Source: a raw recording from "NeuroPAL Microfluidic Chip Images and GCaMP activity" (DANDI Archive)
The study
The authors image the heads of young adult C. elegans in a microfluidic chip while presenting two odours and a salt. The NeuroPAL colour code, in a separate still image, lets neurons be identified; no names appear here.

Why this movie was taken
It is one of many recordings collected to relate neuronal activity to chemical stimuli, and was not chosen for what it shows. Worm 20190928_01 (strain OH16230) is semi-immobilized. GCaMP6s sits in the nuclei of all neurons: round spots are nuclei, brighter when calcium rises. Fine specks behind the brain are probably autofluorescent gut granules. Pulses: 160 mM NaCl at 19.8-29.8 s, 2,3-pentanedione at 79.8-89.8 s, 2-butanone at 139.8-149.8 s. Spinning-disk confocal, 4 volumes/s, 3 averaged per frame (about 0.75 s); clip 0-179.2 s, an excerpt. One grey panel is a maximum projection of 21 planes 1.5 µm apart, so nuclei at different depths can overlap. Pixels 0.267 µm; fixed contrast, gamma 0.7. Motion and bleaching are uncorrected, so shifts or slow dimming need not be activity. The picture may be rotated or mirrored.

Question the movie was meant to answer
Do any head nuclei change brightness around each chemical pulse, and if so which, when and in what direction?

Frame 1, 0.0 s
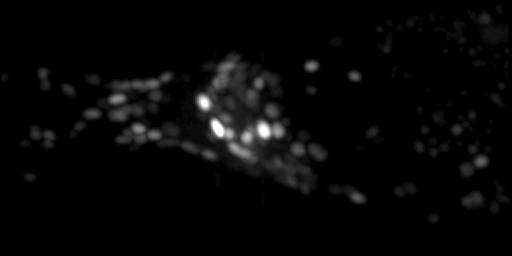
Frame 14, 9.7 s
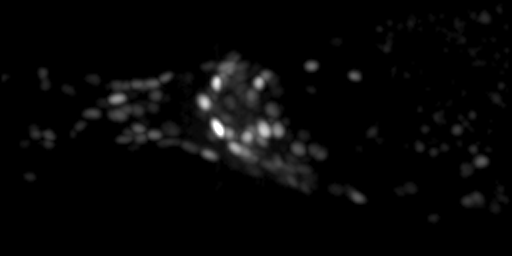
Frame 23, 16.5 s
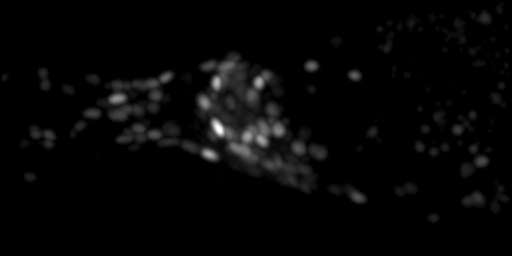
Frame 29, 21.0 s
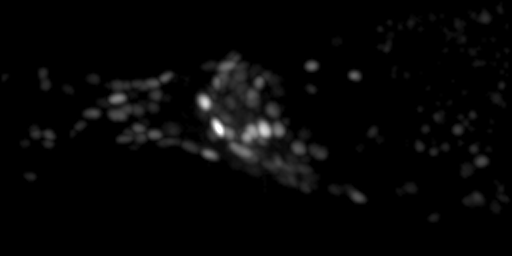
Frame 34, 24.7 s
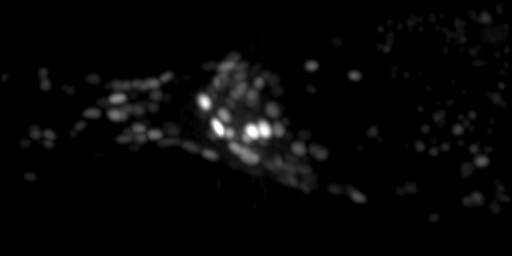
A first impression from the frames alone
A large diffuse body in the presumed gut glows intermittently, perhaps about every 30 s. The notes treat this region as inert granules. In the contact sheets, a faint round patch, clearly wider than a neuronal nucleus, shows at about 0, 25.5-30, 56, 87-90, 118, 148 and 179 s and is faint or absent in most sampled frames between. The spacing looks close to 30 s, both with and without stimuli. Intestinal cells have large nuclei and show rhythmic calcium rises that drive the defecation programme (established). Leaky GCaMP6s in a gut nucleus would make this a free readout of that rhythm next to whole-brain activity (inference). The period would be shorter than the usual roughly 45-50 s. The patch is very dim and sparsely sampled, so a periodic stage, valve or light artefact, or a body moving into the stack, remains possible.

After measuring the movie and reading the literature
One large gut-region body flashes every 30 seconds
In one of six worms filmed for brain activity, a large dim body among the gut granules lit up for about five seconds every 30 seconds; it may be a gut-cell nucleus reporting the gut's own calcium clock, but which cell it is, and why it flashes, were not tested.

What is missing comes first. The identity of the flashing body was not tested: there are no depth planes, no gut marker and no colour still, and the same rhythm was found in 0 of 5 other worms. What follows concerns one body in one worm.

The observation itself is solid. A smooth body among the gut granules brightens seven times in 179 s. Six complete onsets lie 28-31 s apart (mean 29.9 s, variation 4.5%), each rising within about 1.5 s and lasting about 5 s. Its half-maximum area is 329 px, against 40-96 px for nine isolated head nuclei. It stays put during each event and drifts with the worm's tissue across the movie, so it is part of the animal.

Could the processing have made it? A maximum projection hides depth, so a body moving in z could look like a flash; nothing shifts sideways, but z movement is not excluded. Three-frame averaging limits timing to 0.75 s and cannot make a 30 s rhythm. Zero-clipping inflates the relative amplitude and hides the resting outline. The three-minute excerpt gives only five intervals, and the field edge cuts the body. A lamp flicker is unlikely, because the steadiest head spots are flat, though head spots as a group rise by 1.3% and nearby dim granules by about 4.5%, both above surrogates.

Three of three pulses were followed by an onset after 5-6 s, but three other onsets fall midway between pulses with equal amplitude, so pulses do not simply drive it. Because the period is half the pulse spacing, entrainment remains open.

The best reading is an anterior intestinal nucleus with leaked sensor, showing the gut's calcium clock (about 65%). The intestine is the known defecation pacemaker, with tight timing (PMC2409367), and neuronal promoters can leak into intestinal nuclei in some animals (PMC7282515). Against this, the period is shorter than the usual 45-50 s, immobilized worms elsewhere cycle at about 45 s (PMC9120479), paralysed unc-13 mutants are slower still (PMC3784516), and no head neuron follows it.

The five negative worms say little about how common this is: a patch this bright would have been seen where searched (30 of 30 planted copies), but the same cell may be out of view.

Gut calcium rhythm is well known. What may be new is an accidental nuclear readout beside a brain recording, at 30 s. Neither linked source paper could be read. The raw planes, the NeuroPAL still and the full recording would settle most of this.

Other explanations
1. Another large non-neuronal cell (muscle, hypodermis, coelomocyte): about 15%. For: a projection cannot name the cell, and unc-119 leak also marks hypodermal nuclei. Against: it lies in the granule field, and such regularity is not expected of these cells (established knowledge).
2. Stimulus-entrained rhythm (overlaps with the main reading): about 10%. For: the period is half the 60 s pulse spacing, and 3 of 3 pulses were followed by an onset after 4.9-6.0 s. Against: the 3 other onsets fall midway with equal amplitude (mean 1.96 against 2.01 in pulses), and an event preceded the first pulse of the clip. With a 30 s comb the three matching phases amount to one coincidence, not three. A purely stimulus-driven response is contradicted; entrainment is not.
3. Lamp, stage, valve or camera artefact: about 4%. For: small rises of 1-2% in head spots and bright specks exceed surrogates. Against: the patch rises 5-fold, the 12 steadiest head spots are flat, the patch drifts with the tissue, and timing jitters by 1.3 s.
4. Movement in z into the imaged stack: about 7%. For: no planes available; the cell is at the field edge. Against: no lateral step, fixed outline, fast rise and slow decay.
5. Autofluorescence or gut pH rhythm: about 4%. For: nearby dim granules rise by about 4.5% at events, though scattered light from the patch would do the same. Against: the patch is smooth and unlike the granules.

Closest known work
Nearest: PMC2409367 (passages opened): defecation rhythm with a mean of 45-50 s at 20 C, tightly regulated; periodic calcium in posterior intestinal cells and waves sweeping forward; flr-1 mutants cycle at 18 s. Same: a regular gut-region rhythm. Left as new, if the cell is intestinal: an apparent nuclear readout, in the anterior, beside a brain recording, at 30 s.
PMC9374441 (passages opened): cameleon in int9 of freely moving animals on food. Same: regular gut calcium peaks. Differs: deliberate gut sensor, posterior cell.
PMC9120479 (passages opened): AVL and DVB spike at about 45 s in immobilized worms, following the gut pacemaker. Same: rhythm persists when immobilized. Differs: enteric neurons; I find no locked head spot.
PMC7282515 (passages opened): unc-119 promoter marks very large nuclei identified as intestinal in some animals. Same: leak into gut nuclei. Differs: fixed tissue, no calcium; I did not check which promoter OH16230 uses.
PMC4657007 (passages opened): 50-60 s cycle in fed animals. PMC3784516 (passages opened): 78.5 s cycle in paralysed unc-13 mutants, opposite to the short period here.
PMC10542313 (passages opened): nuclear GCaMP toolkit; nothing on intestine in the passages returned.

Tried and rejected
Lamp flash: steadiest head spots flat, though head spots as a group rise 1.3%. Tissue movement: no step; centroid stays within 1.3 px during events. Direct stimulus response: 3 of 6 onsets have no pulse and equal amplitude. A head neuron locked to the rhythm: best below the surrogate 95% level. Spots in the event-triggered head map and large early head changes (+18%, +13.5% at the first two events, then -1 to -6%) are inconsistent across events. A gut-wide rise: above surrogates but shared weakly by the head, so not claimed. Same rhythm in five other worms: not found, with 30 of 30 planted copies recovered. An early block-score detector picked up bleaching and neurons and was replaced.

